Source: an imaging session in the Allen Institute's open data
# An hour of 40 Hz flicker changes which neurons are active in visual cortex, but hardly how active the cortex is

Ten minutes into this recording, a light began to flash forty times a second, and it kept flashing for an hour. Averaged over 3,411 neurons, the mouse's primary visual cortex seemed barely to notice: activity jumped for less than a second and returned to its previous level. Beneath that flat average, hundreds of neurons had become active and hundreds had gone quiet. The exchange lasted the whole hour. Some cells even reversed their response to running. When the light stopped, the displaced neurons came back, a minority of them overshooting for a minute or two, and resumed much of their old behaviour.

## The circuit and the experiment

The upper layers of primary visual cortex (V1) combine signals from the eye, relayed through the thalamus and layer 4, with signals about the animal's movement and arousal. Excitatory pyramidal cells make up most of the population. Local inhibitory cells pool their activity and hold it in check.

Flicker at 40 Hz is of interest because one hour of it was reported to lower amyloid in mouse models of Alzheimer's disease, although a later five-week study found no such benefit (Yang and Lai, 2023, eNeuro). Electrical recordings show that the rhythm weakens at each stage of the visual pathway. Thalamic neurons follow it well, V1 neurons much less, and the superficial layers only weakly. The cortical cells that do follow are mainly fast-spiking inhibitory neurons (Schneider and colleagues, 2023, Cell Reports). The present session addresses a slower question: what does each neuron do over the whole hour?

The animal was a six-month-old male from the Allen Institute's open data, head-fixed on a disc, with no recorded task or reward. It ran 61% of the time. Excitatory and inhibitory neurons alike expressed the calcium indicator jGCaMP8s, tethered to ribosomes to concentrate it in cell bodies, so the two classes cannot be told apart here. Eight planes, each 400 µm square, were imaged 9.5 times a second at depths from 55 to 320 µm, mostly in layer 2/3. Activity is given as ΔF/F, the percentage by which a cell's fluorescence exceeds its own low baseline. Its ratios are not ratios of firing rate.

The session is labelled as a 40 Hz experiment, but its stimulus log lists only movies. The flicker is known because a little of its light reached the microscope's detector. It was a square wave at 40.0 Hz, on for half of each cycle, and lasted 3,600 seconds. Ten minutes of recording preceded it and 6.6 minutes followed. The numbers below exclude this stray light.

The log has movies playing throughout. One 81-second film was repeated twenty times, all during the flicker, and left no detectable trace: the average neuron's correlation from one repeat to another was 0.0004, no better than chance. The screen may have been hidden or outshone, so this is not evidence that flicker abolishes vision. The background lighting is unknown, and if the movies were visible before and afterwards, some cells that went quiet may simply have lost that input.

## Rising and falling cells cancel

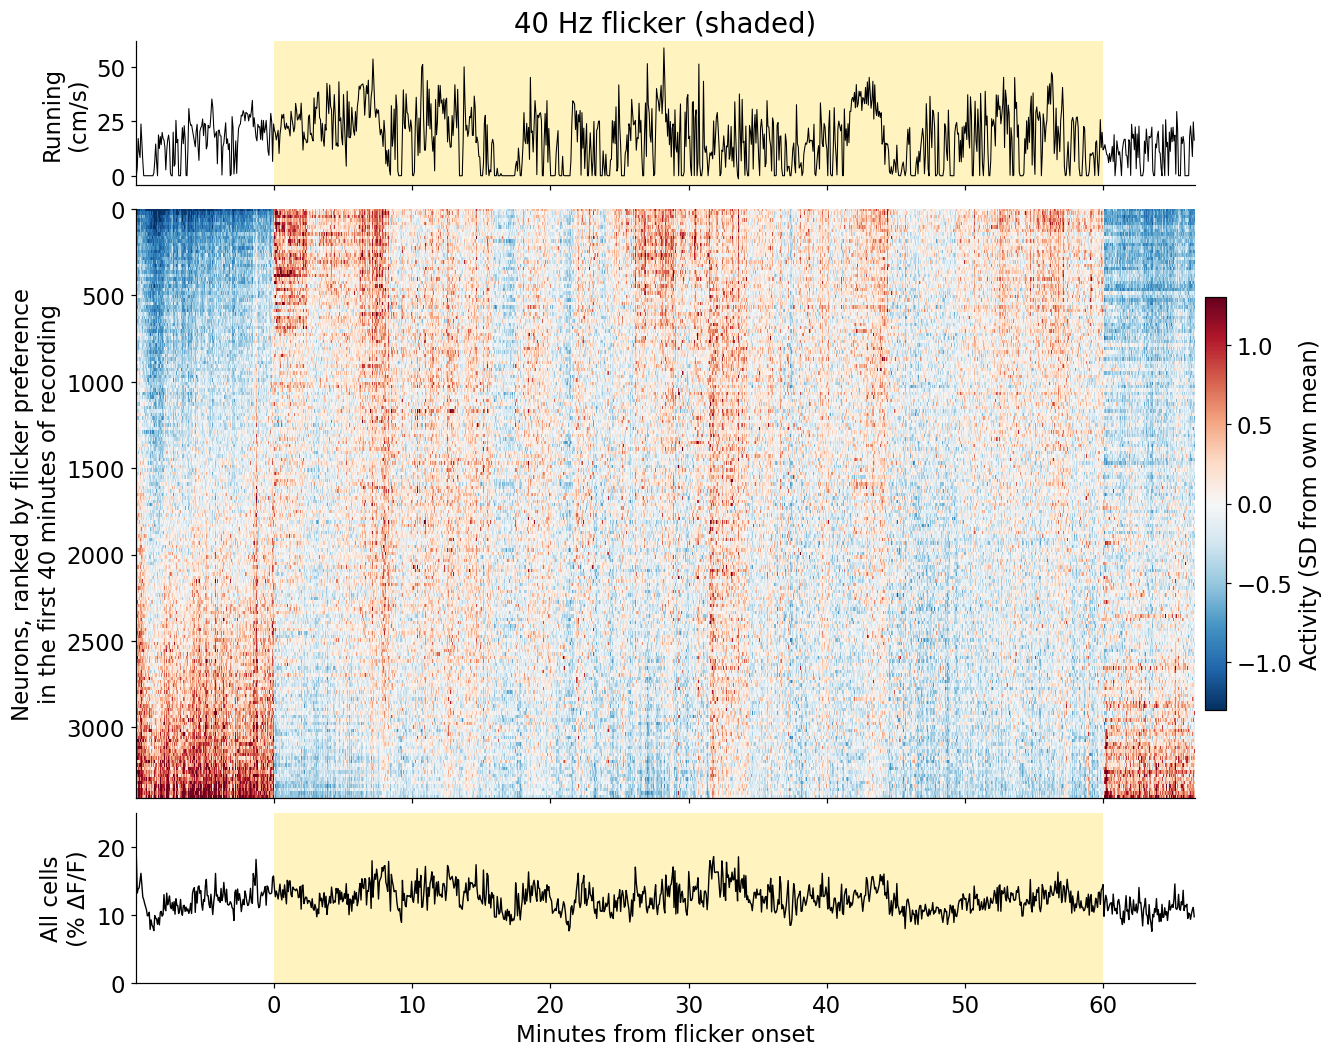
*Running speed, the activity of all neurons (each row averages 20 cells), and their mean. The ranking uses only the first 40 minutes of recording, so the reversal at the end of the flicker is an independent confirmation.*

When the light came on, mean activity doubled from about 12% to 24% within a third of a second, a peak that a few dozen spontaneous bursts also reached. It was back near its old level by one second. Over the first minute it differed from the preceding minute by only −0.3 percentage points.

In that same minute, 315 neurons (9.2%) rose and 290 (8.5%) fell by more than three standard deviations of their usual minute-to-minute change. At other moments in the session, an average of 0.8% of cells changed this much in either direction, and never much more than 8%. The rising cells went from 7% ΔF/F to 56% at five to ten seconds. The falling cells went from 29% to about 3%. Locomotion barely changed, averaging 20 cm/s in the minute before and 21 cm/s in the minute after.

The balance held over the hour. With running and rest weighted equally, mean activity was 11.6% before the flicker, 12.5% and 11.8% in its earlier and later parts, and 10.8% afterwards. Yet the identity of the active cells signalled the light almost perfectly. A weighted sum of neurons, fitted to the first 40 minutes of recording, correctly labelled every one-second sample from the last 25 minutes of flicker and 98% of those after it ended.

The probable mechanism has two parts. The visual pathway contains separate channels for increases and decreases in light, so a brighter scene should add drive to some cortical cells and withdraw it from others. Local inhibition, recruited by the newly active cells, could then suppress the remainder until the total is restored. Neither input nor inhibition was measured, and calcium could miss a sustained rise in fast-spiking inhibitory cells.

## The first responders fade, but the exchange persists

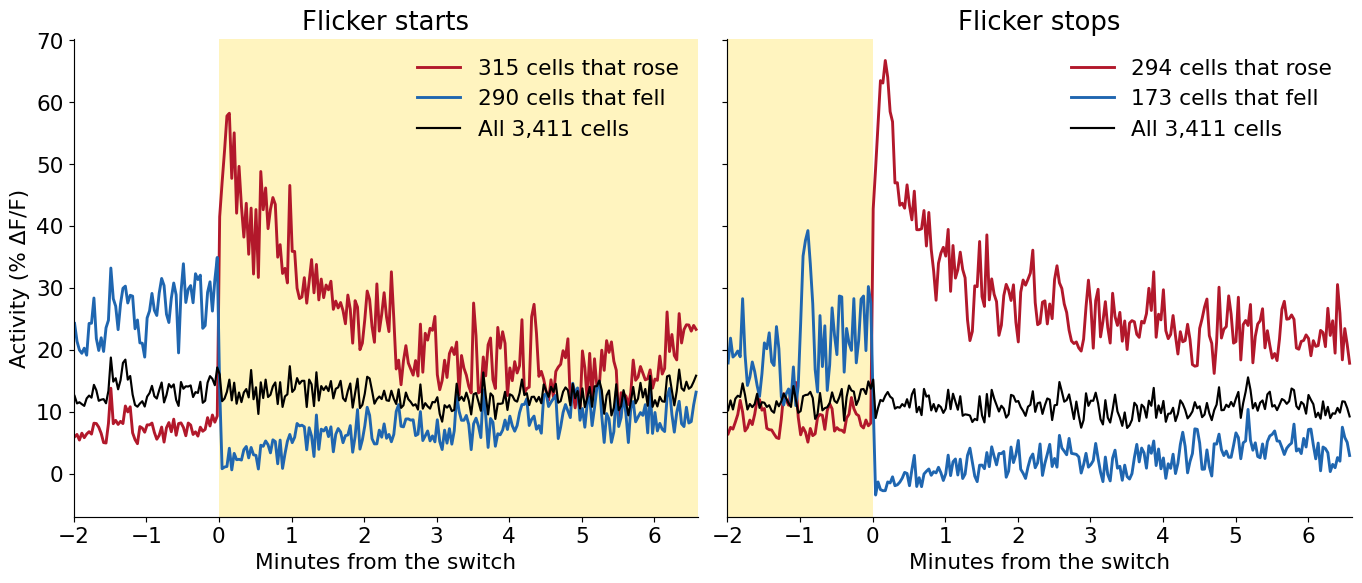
*Neurons that rose or fell at each switch of the light, with flicker shaded. Each panel shows the cells that changed most at that switch.*

The cells excited at onset lost most of their response with a time constant of about 70 seconds. They averaged 29% ΔF/F in the second minute and 19% in minutes two to five. The mouse ran through more than nine-tenths of this period, so it had not simply settled down.

As a group, these cells never adapted completely. They held at 13 to 14% for most of the hour, about twice their original level, and dropped to 5% once the light was off. The suppressed cells recovered to 11 or 12%, half their average before the flicker, stayed there, and returned to 21% only when it ended.

Over the whole population, 13.8% of neurons were lastingly raised and 8.0% lastingly lowered. Here "lastingly" means a shift of at least 0.3 standard deviations of the cell's activity in two separate comparisons: minutes 10 to 35 against the time before flicker, and minutes 35 to 60 against the time after. Only 1.5% of cells shifted that far in contradictory directions. A cell's preference for flicker was moderately stable, with a correlation of 0.61 between the two comparisons, or 0.36 with the periods paired further apart in time.

Much of the lasting change was in place from the start. Of the lastingly raised neurons, 56% had risen by that margin within the first minute, nearly as many as in a typical later minute (60%), although only 27% were among the strong responders at onset. Just 8% first dipped by as much and then climbed over several minutes. Light adaptation in the retina and depression of thalamic synapses could both explain the fading. As the first responders weaken, they may also release other cells from inhibition, which would explain the few late arrivals. That last step is a guess.

## The end of the flicker is nearly as strong an event as its start

When the light stopped, 294 neurons (8.6%) rose sharply and 173 (5.1%) fell. The rising group responded within about 0.2 seconds and reached 64% ΔF/F at five to ten seconds, from 8% in the last minute of flicker. Its activity then declined with a time constant of about 43 seconds, far slower than the indicator decays, so the cells presumably kept firing. The population mean again returned to about its previous level within a second.

These cells were not general detectors of change. Only 11 neurons rose at both the start and the end, where chance overlap would give 27. Instead, they were mostly cells that the flicker had been holding down: 81% had been more active before it than during it, compared with 48% of all neurons. The group had averaged 19% before the flicker and about 10% during it, and four to six minutes after its peak it was still at 23%.

Most suppressed cells did not overshoot, however. Only a quarter of those that fell at onset joined this rebound. As a whole, that group simply returned to its old level, averaging 22% in the first minute afterwards against 23% before the flicker.

The rebound looks like a cortical counterpart of an afterimage. A pathway adapted to an hour of added light should treat the return of the old lighting as a darkening, and drive the cells that prefer darkness until it readapts. Release from prolonged inhibition within cortex could contribute.

## Under continuous flicker, the population switched between two patterns

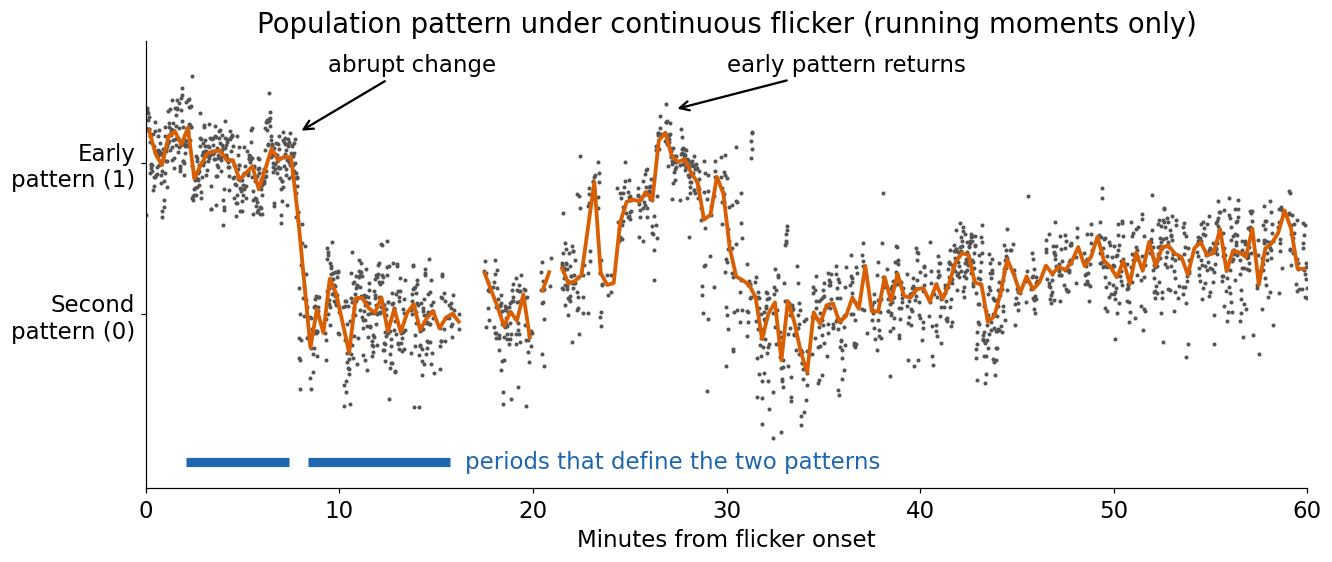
*Each dot is one second of running. Its height shows whether the population resembles its early pattern (1) or the pattern that replaced it (0). The orange line is the median over 20 seconds.*

Smooth adaptation does not account for everything. For almost eight minutes the population held one broad pattern of activity, with a smaller step at 2.4 minutes. Then, in about four seconds, it moved to another.

The early pattern later returned. On a scale where it scores 1 and its replacement 0, the population climbed back to 0.76 during minutes 25 to 31. It wavered, fell to 0.01 for the next ten minutes, and then crept up to about 0.4, close to the 0.3 it scored with no flicker at all. Largely the same cells were involved both times. Their changes at the two departures from the early pattern correlated at 0.69, and at between 0.53 and 0.76 in each of the eight planes. About 7% of neurons were consistently more active in the early pattern and 14% consistently less, while 0.4% behaved in opposite ways on the two occasions.

Running speed does not explain the difference. The mouse ran at 29 and 27 cm/s in the two defining periods, and the difference persisted at matched speeds. Both departures did, however, come around stretches of slow, halting movement, and the two patterns were less distinct at rest. The stray light changed by no more than about 2% across either transition, although it grew gradually by a quarter over the hour, so the lamp itself may have brightened.

One guess is that the eye changed. A shift in gaze, pupil size or eyelid opening would alter the light on the retina. A change in arousal is equally possible, and no eye measurements were available to decide. A shift in focus is less likely, because fast calcium transients also showed the switch.

## The light changes what running does to a neuron

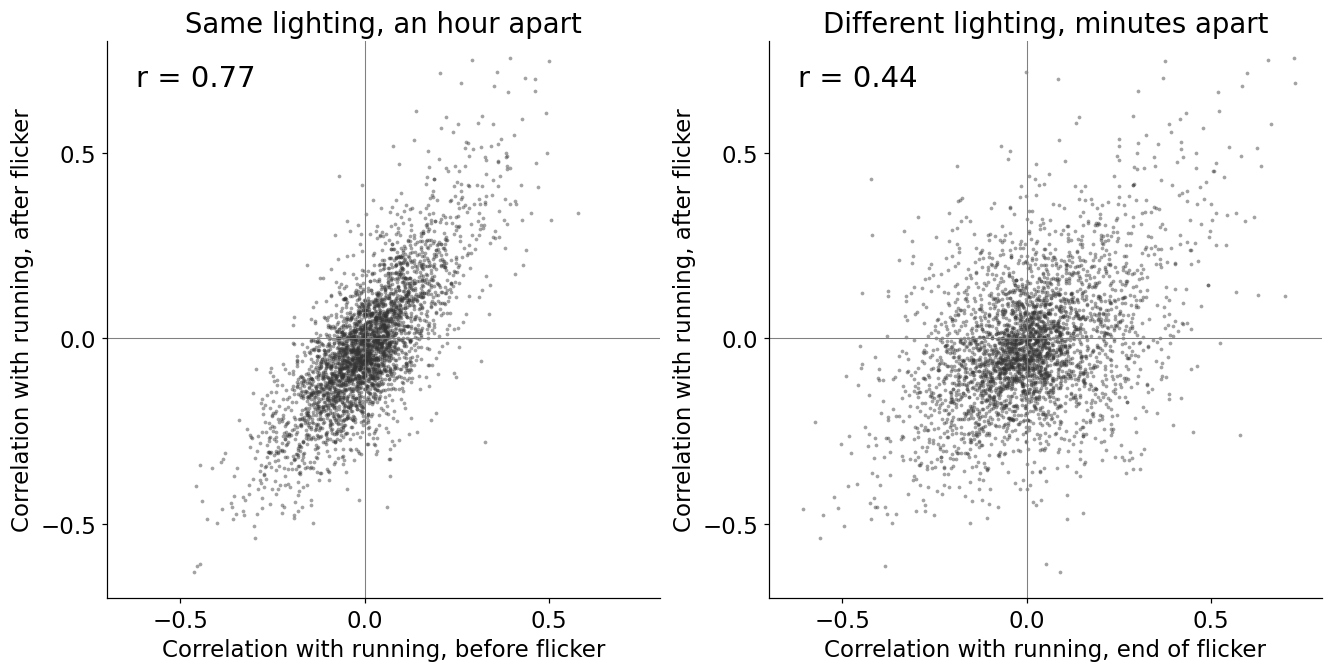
*Each dot is a neuron, placed by how its activity correlates with running in two periods.*

Running divided the population. Under flicker it reliably excited 37% of neurons and suppressed 30%. Without flicker, where there was less recording time to detect an effect, it excited 21% and suppressed 25%.

In a given lighting, each cell's relation to running was a stable trait. It correlated at 0.77 between the periods before and after the flicker, an hour apart, and at 0.76 between early and late flicker. Between the last nine minutes of flicker and the minutes just afterwards, the correlation was only 0.44. Slow drift would have produced the opposite ordering. Other comparisons across the two lightings gave 0.44 to 0.62, so the light altered the trait without erasing it.

Some neurons reversed outright. Of 669 cells clearly modulated by running both before and after the flicker, 0.9% changed sign. Of 680 clearly modulated both in late flicker and just after it, 19% did, as did about 13% between the opening period and early flicker. Over the whole session, 130 neurons were suppressed by running without flicker but excited by it under flicker, and 57 did the reverse. The 130 had much the same resting activity throughout, about 11% ΔF/F. Running took them down to 7% before the flicker, up to 20% during it, and down to 4% afterwards.

Part of the disagreement arises because different cells are active in the two conditions. Among 738 neurons that were comparably active in both, the gap narrowed but remained, at 0.80 against 0.57. Brain movement is an unlikely source: along the one axis that could be measured, running displaced the tissue by less than 2 µm, and fast calcium transients showed the same dependence on lighting.

The effect of locomotion in V1 is known to depend on visual context. Somatostatin-expressing inhibitory cells and excitatory cells are largely unresponsive to running in darkness but respond to it during visual stimulation (Pakan and colleagues, 2016, eLife). The reversals here would follow if running strengthened both excitation and inhibition, with the light determining which is larger for a given cell. Pupil dilation during running offers a simpler route, since it would admit more of the flicker.

## The earlier organisation returns, with one possible after-effect

The light also changed which neurons fluctuated together, beyond their shared relation to running speed. The pattern of correlations among cell pairs had a similarity of 0.33 between two five-minute periods before the flicker. Its similarity to periods of flicker was only 0.11 to 0.14. After the flicker it recovered to 0.26. Noise lowers all these values, but their order suggests that the light temporarily selected different groups from the existing network. The average strength of correlation stayed near 0.01 throughout, so at the half-second timescale the flicker did not make the population more synchronous.

One property may not have recovered. Before the flicker, running raised mean activity from 10.9% to 12.5%, and during it from 11.1% to 13.2%. Afterwards the mean was 10.8% in both states. The mouse ran about as fast as at the start, though in shorter bouts. Individual cells still responded, but their gains and losses cancelled. The change was less clear in fast calcium fluctuations, which kept about half of their boost from running.

Bright flicker at 40 Hz is known to raise extracellular adenosine in V1 for up to three hours (Zhou and colleagues, 2024, Cell Research), and adenosine dampens excitatory transmission. It is only a candidate explanation. The net effect of running was already weakening late in the flicker, and readaptation of the eye or a tiring mouse could produce the same result.

## Opposite cells are neighbours, and depth matters modestly

Excited and suppressed neurons were intermingled. Two responsive cells within 30 µm of each other in a plane changed in the same direction at onset 60% of the time, against 52% for cells more than 200 µm apart. A faint similarity extended vertically: onset responses of cells in different planes, within 50 µm of the same vertical line, correlated at 0.03, against zero for shuffled positions.

Moment-to-moment correlations were also weak and local. They fell from 0.023 at 20 to 30 µm to 0.010 beyond 300 µm, and followed almost the same curve with and without flicker. Weak clustering of tuning is known in mouse V1 (Ringach and colleagues, 2016, Nature Communications), as are patches biased towards light or dark (Tring and colleagues, 2022, Nature Communications). Shared thalamic input is a plausible source here, although blurred fluorescence from neighbours may add to the shortest-range values.

Lasting excitation was much commoner at 200 to 320 µm, where it involved 21% of neurons, than at 55 to 160 µm, where it involved 3%. That contrast probably overstates the biology. Calcium signals in the upper planes stood out less from noise, and the step coincides with the division between the microscope's paired planes. By a measure that ignores steady shifts in brightness, the share of cells whose calcium fluctuations at least doubled in power under flicker was 27% in the deep planes and 18% in the upper ones. Among clearly active cells, there was no difference at all.

The deepest plane stood out on both measures. At 320 µm, 28% of neurons were lastingly raised and only 6% lowered, and mean ΔF/F rose by a third, so there the exchange was not balanced. This depth is probably near the top of layer 4, where direct thalamic drive may outweigh suppression.

## What one session can say

These findings come from one mouse and one exposure. The imaging could not establish whether spikes locked to individual flashes, and there was no steady light or other frequency for comparison. Everything described could therefore be a response to added light, with nothing specific to 40 Hz. The session does show that a nearly unchanged average can conceal a large and mostly reversible redistribution of activity, in which some neurons are held above their usual level for a full hour while their neighbours are held below it.

